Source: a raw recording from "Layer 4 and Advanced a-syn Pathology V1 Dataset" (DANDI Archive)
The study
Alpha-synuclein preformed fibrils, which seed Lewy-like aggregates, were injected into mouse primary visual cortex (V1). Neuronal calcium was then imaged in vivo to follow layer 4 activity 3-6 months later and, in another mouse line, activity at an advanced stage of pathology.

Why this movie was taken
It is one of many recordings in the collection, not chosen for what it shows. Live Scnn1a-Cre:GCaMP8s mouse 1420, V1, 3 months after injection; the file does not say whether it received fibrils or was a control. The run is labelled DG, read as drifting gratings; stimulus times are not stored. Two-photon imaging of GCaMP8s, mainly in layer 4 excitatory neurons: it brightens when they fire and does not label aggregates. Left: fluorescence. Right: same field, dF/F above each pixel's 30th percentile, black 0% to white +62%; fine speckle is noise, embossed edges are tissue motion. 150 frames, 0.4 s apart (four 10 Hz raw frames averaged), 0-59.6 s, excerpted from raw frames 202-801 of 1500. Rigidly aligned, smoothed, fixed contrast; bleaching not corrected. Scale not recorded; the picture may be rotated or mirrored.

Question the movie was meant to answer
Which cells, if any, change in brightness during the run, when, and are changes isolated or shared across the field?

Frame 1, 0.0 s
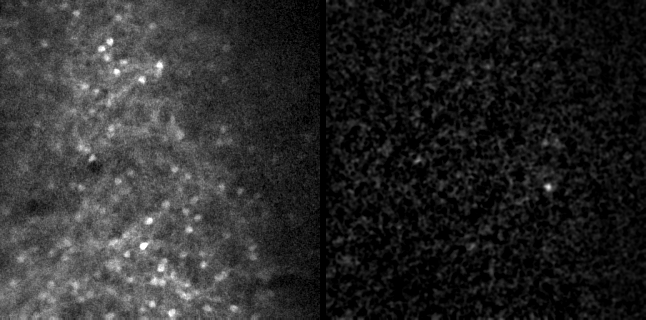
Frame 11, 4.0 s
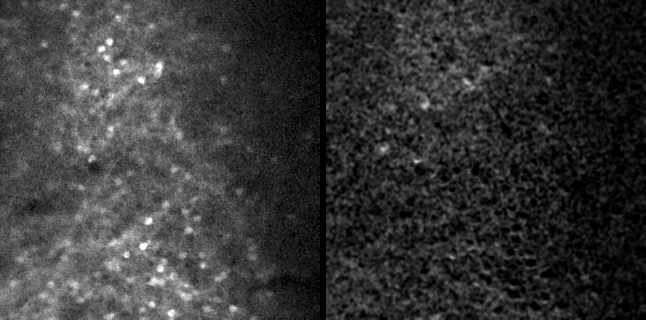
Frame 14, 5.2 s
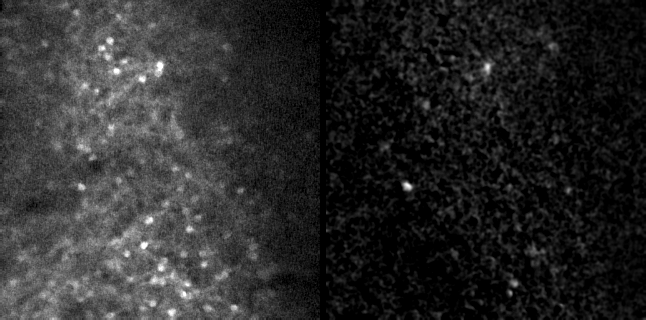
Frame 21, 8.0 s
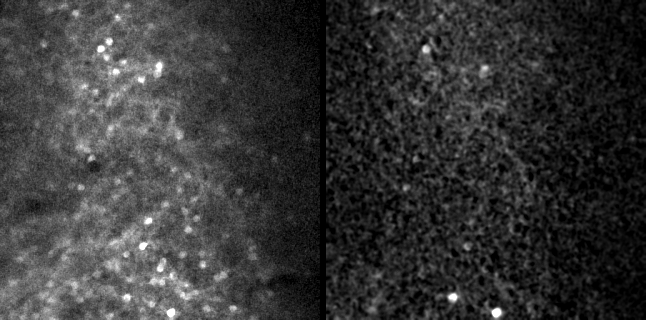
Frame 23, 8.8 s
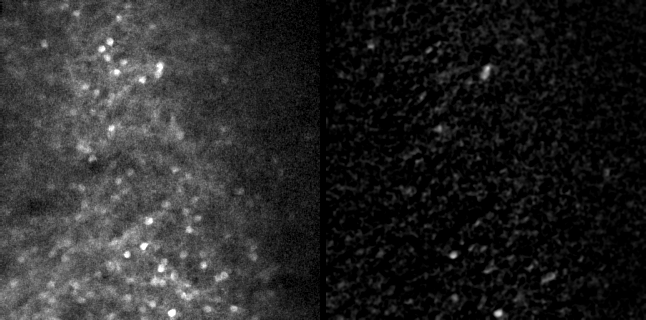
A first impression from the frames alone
Shared rises and lulls seem to follow a cycle of about 4 s, a possible trace of the missing stimulus clock. Seen: many lulls fall close to a 4 s grid (about 1.6, 5.2, 13.6, 17, 21.6, 25.6, 29.6, 33.6, 45.6, 49.6, 53.6, 57.6 s). Many rises fall at another part of that grid (4.4, 8.0, 15.6, 20.0, 23.6, 27.2, 31.2, 35.2, 43.2, 47.6, 50.8, 55.6 s). The notes treat these as irregular. Exceptions: no rise near 12 s, a rise at 37.6 s where a lull is expected, and extra rises at 18.0 and 58.0 s. Inference: a repeated stimulus-and-blank schedule could do this. A spontaneous slow rhythm is the alternative. I picked the period after seeing the times, so it is a hypothesis.

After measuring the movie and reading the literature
Hidden four-second stimulus clock visible in V1 glow
The glow of the visual cortex in this mouse rises and falls about every 4 seconds, as in two other mice shown gratings and at a similar time after recording onset, but not measurably in its one no-stimulus clip, so it is probably the response to a repeating stimulus whose timing was not saved.

Primary visual cortex answers a grating with a calcium rise in layer 4 cells and the surrounding mesh of processes. If gratings come on a fixed schedule, the whole field should brighten on it. The first reader suspected such a schedule from lulls about 4 s apart, in a movie without stimulus times. The tests that would settle it (stimulus log, all 1500 frames, a darkness run) cannot be run here.

The rhythm is there. Mean fluorescence has its largest spectral line at 0.25 Hz; 4.0 s fits best, with amplitude about 4% in both halves, and 13 of 15 cycles go the right way. It spans bright region and dim flank and appears in 104 of 200 automatically picked bright spots. Motion does not carry it, and phase is too uniform across the field for a faster rhythm aliased by frame averaging, if the raster fills the 0.1 s frame. But alone it is borderline once a search over frequencies is allowed (p 0.03-0.14), slower swings coexist, and event onsets alone fit 5.5 s better.

The other movies decide it. The period came from the main movie, so they are independent tests. Mice 1998 and 1965 show the line (p<0.00025 and 0.007); a second run of mouse 1420 shows it weakly (p=0.036, with drifting phase); mouse 1004 does not. Thus 4 of 5 grating clips and 3 of 4 mice. In the one spontaneous clip it is not detected, although an injected 4% rhythm would have been; a 2.4% one could have been missed. On the recording clock the four peaks fall between 3.5 and 4.1 s modulo 4. So tight a cluster has chance 0.011 over clips, but 0.06 over three independent mice. The four held-out grating clips summed on that clock peak at 0.250 Hz, p=0.0005 after search; three other mice alone give p=0.014.

I conclude that the cycle is probably a stimulus response with a 4 s trial, started at a nearly fixed time relative to recording onset (about 90%). That is inference; the rhythm and its alignment are what is seen. A monitor leak fits the main clip poorly but could contribute in 1998 and 1965. Laser modulation would have to spare the spontaneous run. Entrained movement or arousal could contribute. Grating/blank split and direction order were not recovered.

The biology is ordinary: coherent grating-driven neuropil responses are published (PMC5519560). The record gives no protocol and no source paper was found. What remains new is practical: these recordings might be aligned to their missing stimulus.

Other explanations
Spontaneous or arousal rhythm near 0.25 Hz: about 6%. For: slow shared fluctuations exist in all 6 clips; main clip borderline after search; recording-clock clustering is only p=0.06 over 3 independent mice. Against: same frequency in three mice, clock-coherent sum, not detected in the 1 spontaneous clip.
Laser, gain or other rig modulation tied to recording onset: about 2%. For: amplitude scales with brightness and phase is nearly uniform. Against: not detected in the spontaneous clip; 34, 29, 54 and 16 of 200 spots (main, DG221, 1998, 1965) keep a locked residual after the global trace is removed, 4 of 200 in the spontaneous clip, at chance. Against that argument: 1004 also has 15 of 200, without a field-wide line.
Monitor light leak: about 1% as main cause. Main-clip amplitude tracks F, x-intercept 14 units above dark, not a constant offset. In 1998 and 1965 dim areas have relatively larger amplitude (intercept about 5 units), so some leak, out-of-focus light or display floor is possible there.
Motion or stimulus-entrained movement: not direct in the main clip; in 1965 motion ratios are 2.2 and 4.5, so a contribution is possible. No behaviour is stored.
Aliasing of a faster rhythm by averaging: under 1% for the main clip given a raster filling most of 0.1 s; if each raw frame was itself an average of faster scans the tilt test loses force.
Chance period: plausible for the main clip alone, rejected by the held-out clips.

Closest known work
Nearest: PMC5519560 (opened at passages): mouse V1 layer 2/3 neuropil responds strongly to gratings, more reliably than adjacent cells, coherently across the field. Differs: layer 2/3, 0.5-0.6 s gratings with 1.5 s blanks, known stimulus times, no fibrils. Left as new: only the probable 4 s trial clock of this archive.
PMC6971207 (opened at passages): Scnn1a-Cre layer 4 endoscopic imaging with neuropil analysis; 3 s drifting gratings and 5 s grey; about familiarity.
PMC7092962 (opened at passages): share of cells responding to gratings nearly doubles toward layer 4; 6.5 s on, 13 s blank.
PMC8397766 (opened at passages): 2 s gratings with 4 s grey; fixed schedules are used, different period.
PMC8643497 (opened at passages): two-photon imaging after striatal fibril seeding, somatosensory cortex; spontaneous and whisking activity; passages returned describe no gratings.

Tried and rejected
Stimulus-sequence repeat from cell-pattern similarity: small bumps at multiples of 4 s in the main clip and 1998, no lag that identifies the number of directions. Lag-0 cross-correlation on overlapping recording time: 0.23-0.38 for the longer overlaps among the four clips with the cycle, mostly what a common 4 s cycle gives, so no proof of the same grating order. Event onsets do not single out 4 s in the main clip. Aliasing tested and not supported. The 0.05 and 0.1 Hz lines were not pursued. Fibril effect: untestable, groups are not labelled.

